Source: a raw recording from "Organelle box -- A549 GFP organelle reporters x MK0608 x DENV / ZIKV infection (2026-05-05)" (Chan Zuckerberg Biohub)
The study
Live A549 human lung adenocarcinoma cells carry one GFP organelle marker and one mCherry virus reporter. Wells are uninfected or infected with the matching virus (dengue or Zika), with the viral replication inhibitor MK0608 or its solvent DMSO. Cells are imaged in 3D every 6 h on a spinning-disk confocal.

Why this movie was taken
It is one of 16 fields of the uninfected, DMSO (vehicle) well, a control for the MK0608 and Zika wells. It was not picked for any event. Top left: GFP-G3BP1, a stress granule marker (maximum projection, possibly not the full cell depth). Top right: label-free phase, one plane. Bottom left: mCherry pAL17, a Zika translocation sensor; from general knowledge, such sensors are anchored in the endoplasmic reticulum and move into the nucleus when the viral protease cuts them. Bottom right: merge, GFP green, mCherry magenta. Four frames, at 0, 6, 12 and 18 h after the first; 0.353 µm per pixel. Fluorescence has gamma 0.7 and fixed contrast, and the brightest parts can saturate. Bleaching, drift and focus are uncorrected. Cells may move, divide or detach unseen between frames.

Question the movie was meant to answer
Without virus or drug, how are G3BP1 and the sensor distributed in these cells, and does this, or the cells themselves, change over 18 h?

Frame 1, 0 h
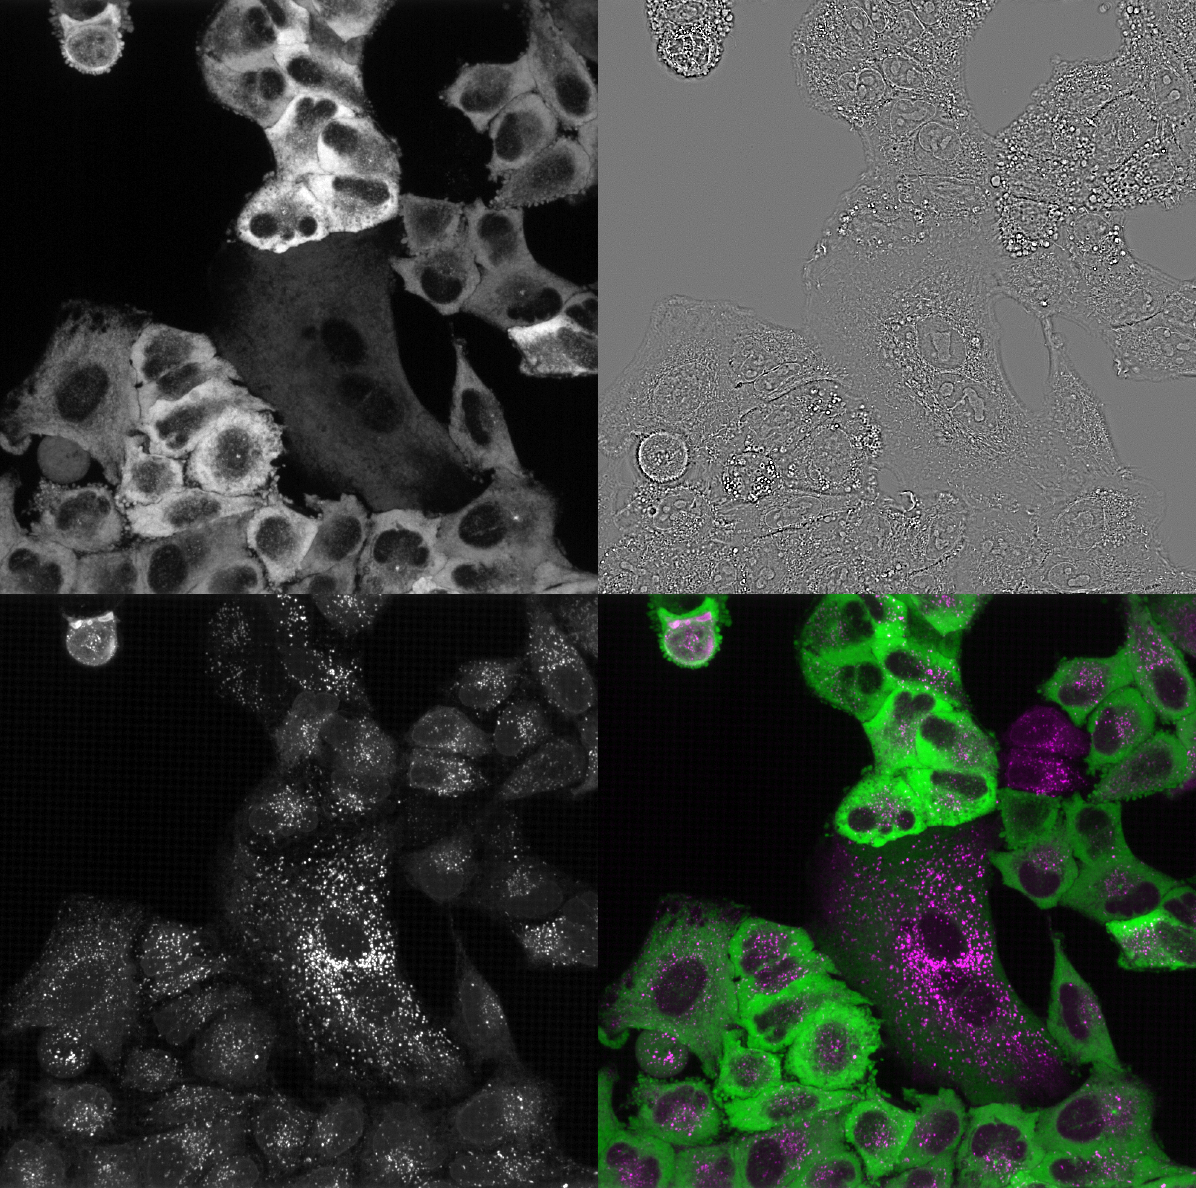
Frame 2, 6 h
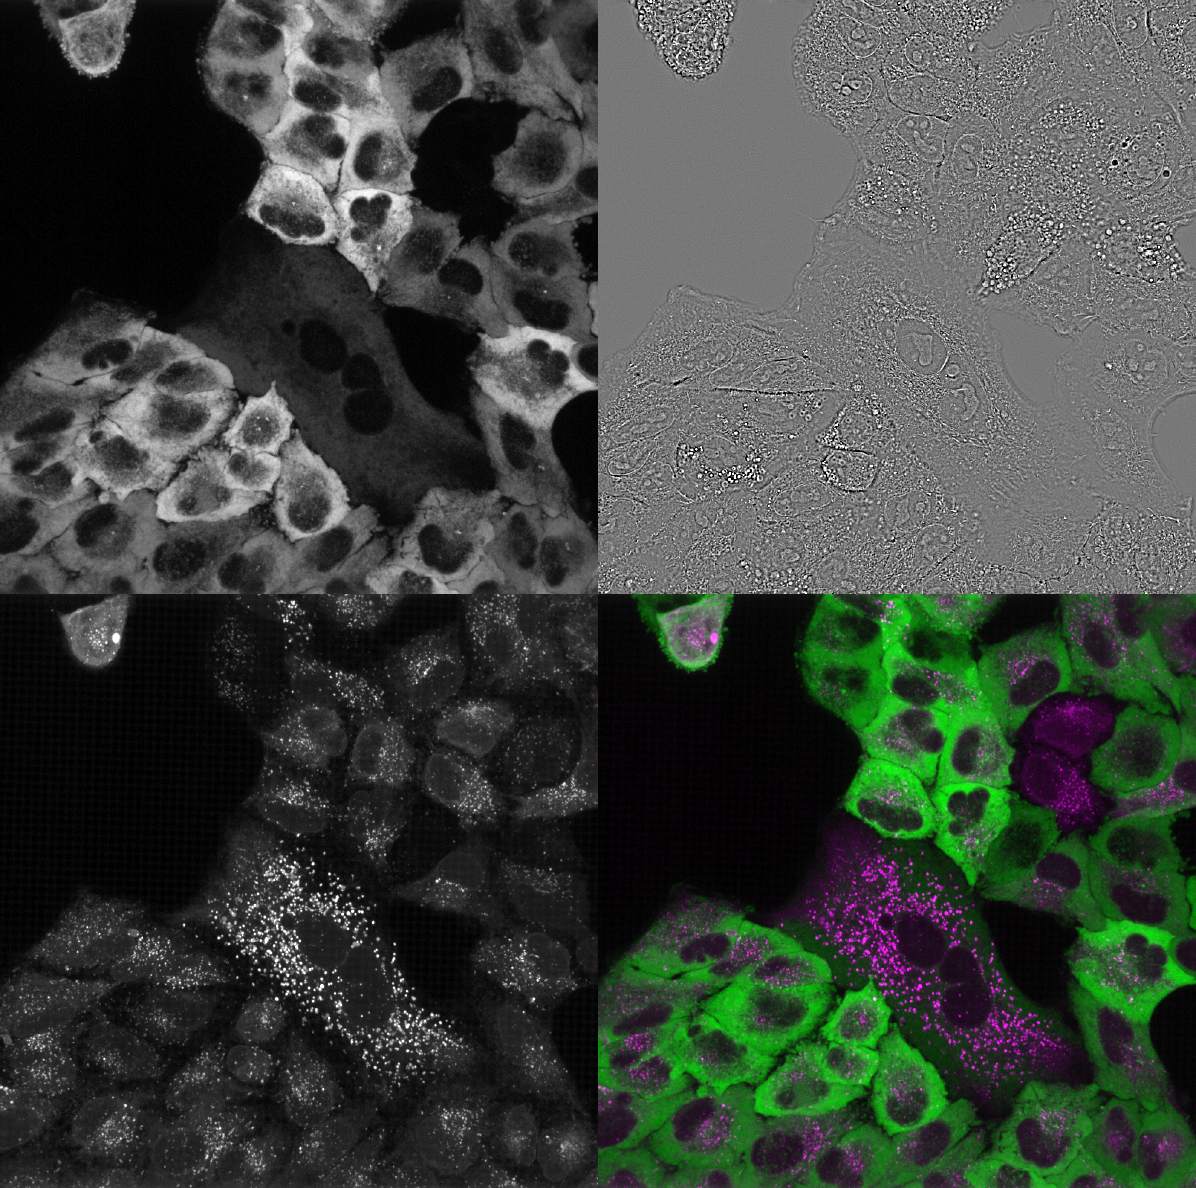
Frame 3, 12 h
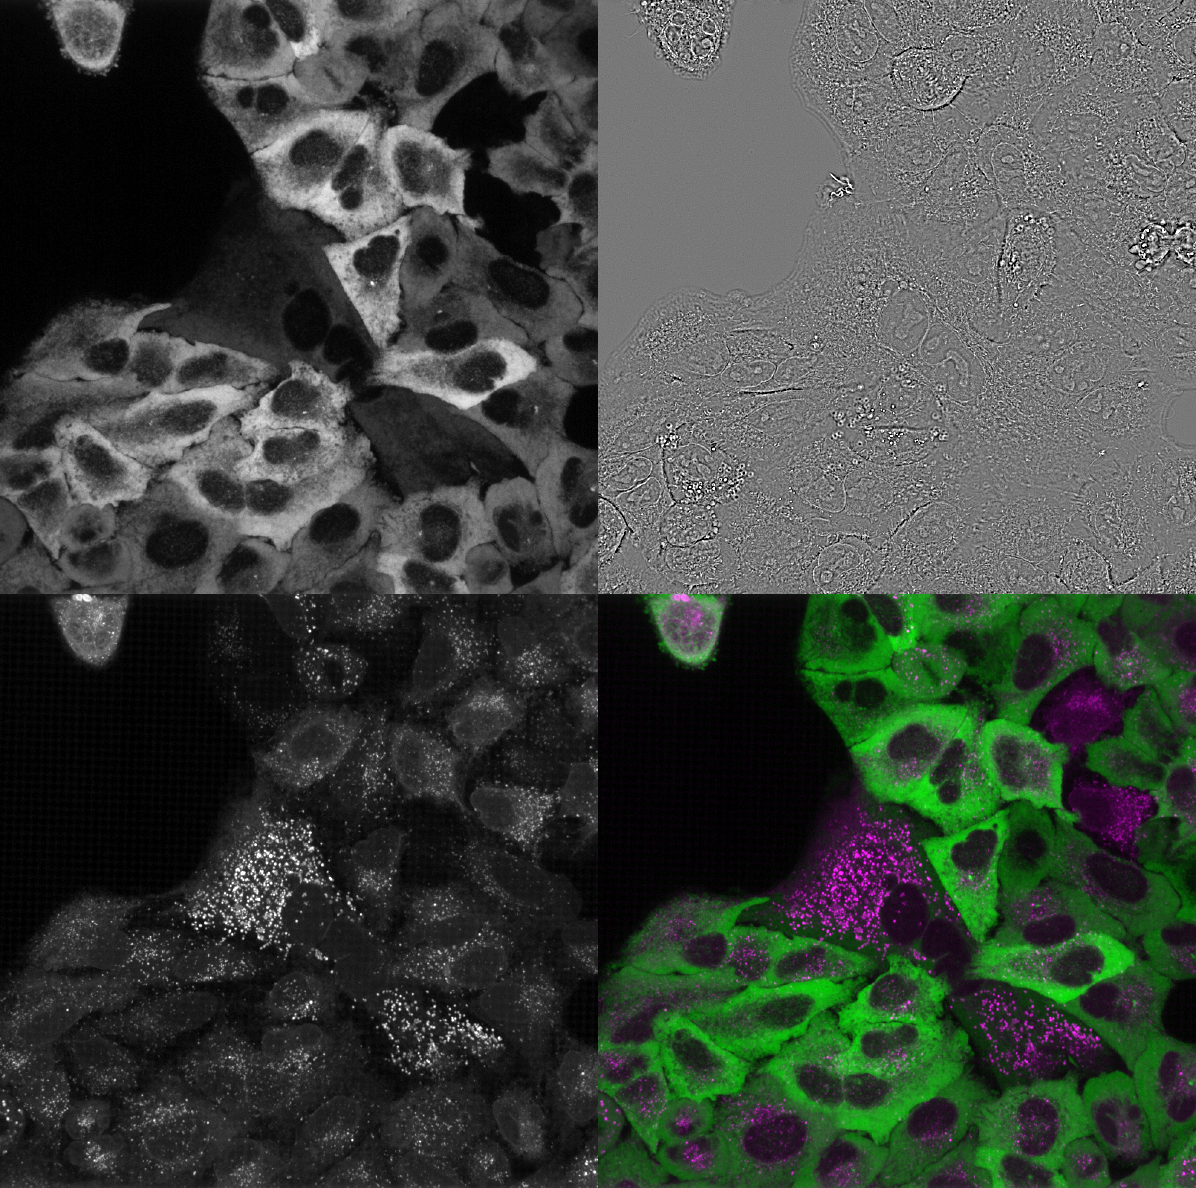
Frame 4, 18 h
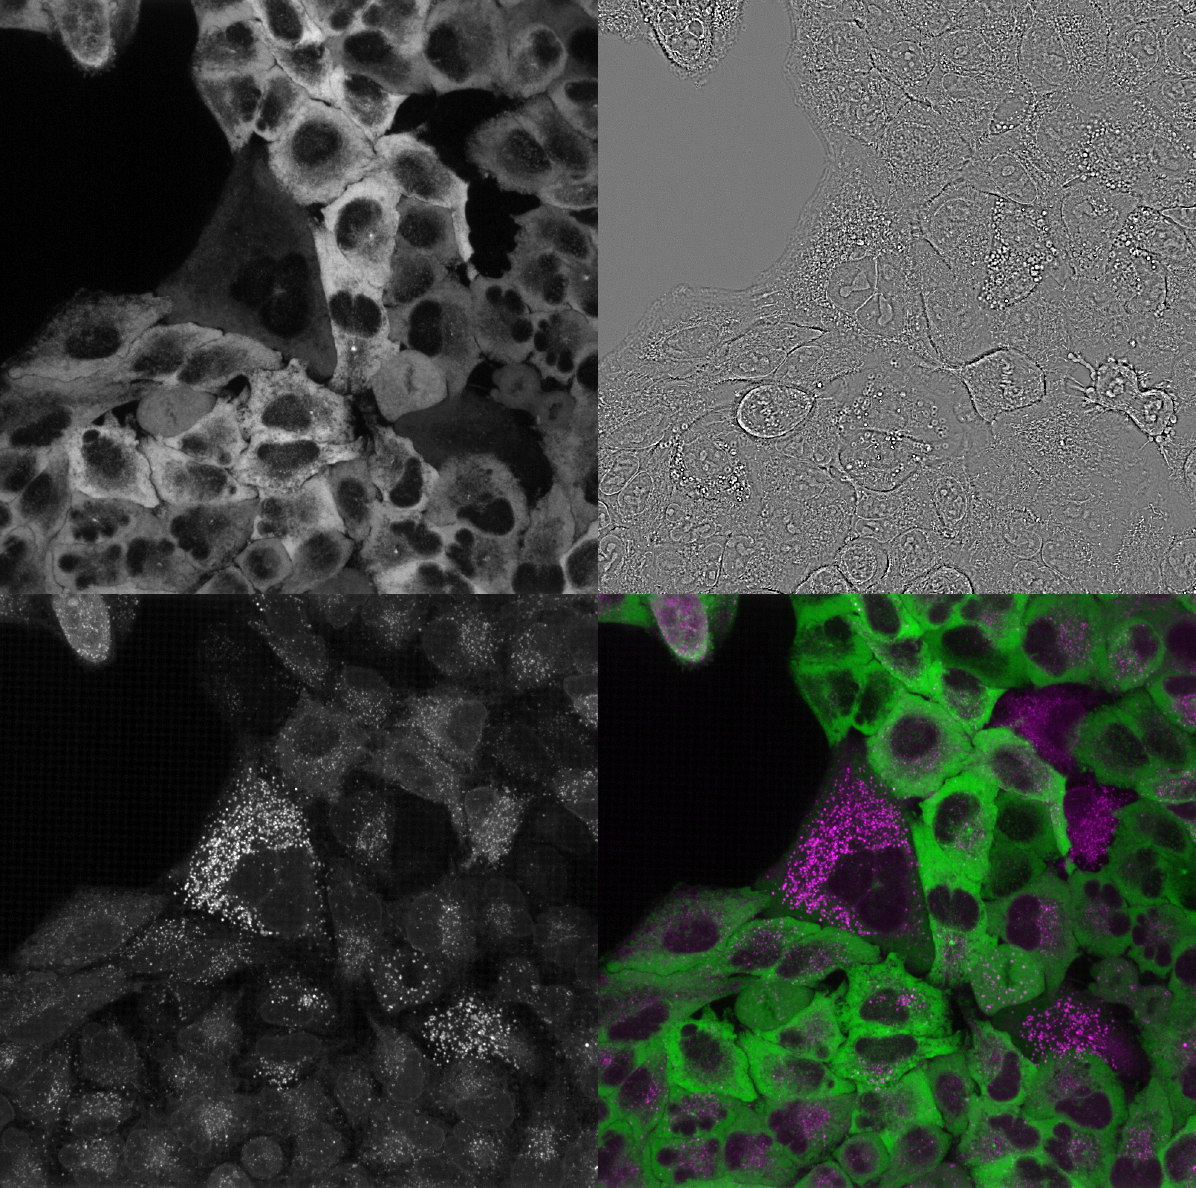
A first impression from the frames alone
The giant cell apparently breaks into a nucleated body and an enucleate piece outside mitosis. At 12 h two lobes full of sensor puncta are joined through a waist that contains a nucleus. At 18 h the main body holds all identifiable nuclei, and a far piece with puncta and diffuse G3BP1 shows none. Both nuclei were in interphase at 12 h, which argues against cytokinesis. Epithelial-type tumour cells are not usually expected to shed large, intact-looking cytoplasts. If confirmed, this would be mechanical fission of a polyploid cell under crowding, leaving a natural cytoplast whose survival and stress response could be tested. A thin tether could still lie under the neighbours or in the dark seam left at the old waist.

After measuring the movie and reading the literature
Giant tumour cell apparently leaves a nucleus-free piece
In one untreated giant lung cancer cell, the only one seen to be pinched in six fields, the two ends lay about 29 micrometres apart six hours later, one holding both nuclei and the other showing none, although a hidden thread between them could not be excluded.

Limits first. This is one cell in one field. Scission was not seen, and neither a bridge under the neighbours nor DNA can be tested in these projections.

The cell. At 0 and 6 h the field holds one very large, flat, G3BP1-dim cell full of bright sensor puncta, with one oval and one bilobed nucleus. No border crosses it, and its GFP is continuous at 6 h.

The waist. By 12 h two groups of brighter neighbours overlap its middle. The bilobed nucleus runs through the waist, complete in mCherry and phase, with its far rim visible in GFP on the far side. So the lobes were still one cell, in interphase.

The split. At 18 h body and piece have blunt facing tips about 29 µm apart and match in dim GFP and puncta. The recognisable nuclei all lie in the body. The largest puncta-free disc is 8.4 µm in radius in the body and 3.3-3.5 µm in the piece; the same test gave 5.4-9.1 µm at 8 of 8 neighbour nuclei. The piece is about 35% of the visible area. The nucleus seems to have left the waist for one side, and the other side became a cytoplast.

Evidence against. 40-60% of the corridor between the tips is covered by bright cells. Its covered part holds 1-6 giant-like puncta, no denser than a neighbour's own, but no positive control shows that a covered bridge would be detected. Seam GFP is low, not zero; a faint patch there is no brighter than 9 of 22 other low-signal spots between bright cells. The projection can hide a bridge and can therefore produce an apparent split. It cannot easily produce the two displaced, rounded compartments or remove a nucleus from the piece. I put complete or nearly complete separation at 0.65 and persistent attachment at 0.28. Neighbour squeezing and opposing traction cannot be told apart, so the mechanical cause is untested.

Repeats. None in five other uninfected fields from two wells; 0 of 4 large cells or groups there clearly split, but none was pinched.

Context. There is no source paper, and the record is silent. Nearest opened is fragmentation of perturbed dendritic cells into cytoplasts; worm distal tip cells without Rac signalling and amoebal cytofission are related. What would be new is the setting: an untreated epithelial tumour giant. Literature coverage was limited. The archive's z-stacks and virtual membrane and nucleus channels are the deciding test.

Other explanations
1. Still joined by a thin tether or basal sheet under neighbours (about 0.28). For: 40-60% of the corridor is covered by bright cells, 1-6 giant-like puncta lie in the covered part, faint GFP in the seam. Against: those puncta are no denser than a neighbour's own, and the uncovered seam has none. There was no positive control: no covered giant puncta were counted at 12 h either, so this test cannot exclude a bridge.
2. Piece is a different pre-existing cell (about 0.02). Against: one cell at 0-6 h, nucleus across the waist at 12 h.
3. Nucleus hidden in the piece or under its overlapping lower neighbour (about 0.05). Against: disc test with 8 of 8 controls, no rim in phase, nuclei accounted for in the body.
4. Mitosis with failed or asymmetric cytokinesis between 12 and 18 h (about 0.03). Against: same nuclear pattern before and after.
5. Death or apoptotic fragmentation (about 0.03). Against: no condensed nuclei or blebbing; both parts spread and hold GFP at 18 h.
Cause is separate: neighbour squeezing and opposing migration cannot be told apart.

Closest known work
Nearest opened: PMC7265309 (passages): dendritic cells without Lfc, or nocodazole-treated, rupture into motile pieces; >25% of Lfc-null cells fragment into migratory cytoplasts. Same: a cell pulled apart outside division, leaving cytoplasts. Differs: perturbed, fast amoeboid leukocytes in channels or gels. Left as new, if real: an untreated binucleate epithelial tumour cell in a closing monolayer, whose nucleus lay in the waist first.
PMC10723291 (opened): C. elegans distal tip cell fragments without Rac-pathway function; the enucleate patch works for a time. Differs: worm, mutant, in vivo.
PMC2645504 (opened): model of locomotion and cytofission, citing cell-cycle-independent fission in Dictyostelium mutants. Differs: theory and amoebae.
PMC13419584 (preprint, opened): natural neutrophil cytoplasts in lung capillaries. Differs: nuclear signal lost, not two pieces.
PMC11394378 (keyword search only, no match): by its abstract, amitotic budding gives nucleated progeny, the opposite outcome.
PMC12341899 (not opened; abstract): locomotion of enucleated cells.

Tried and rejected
GFP-threshold nuclear areas were unstable (leak at 6 h, overlap at 12 h), so conservation of nuclear area is not claimed; nuclei were matched by shape and nucleoli by eye. Straight body-to-piece GFP profiles cross bright neighbours and show neither a bridge nor its absence. The G3BP1 top-hat measure was noisy at low signal, so no stress-granule claim is made. The covered-corridor punctum test had no positive control and is not counted as excluding a bridge. The seam patch proved no brighter than other cracks. Puncta totals fall from 6 to 18 h with focus, bleaching and overlap uncorrected, so only densities are compared. One of ten search slots was not usable.

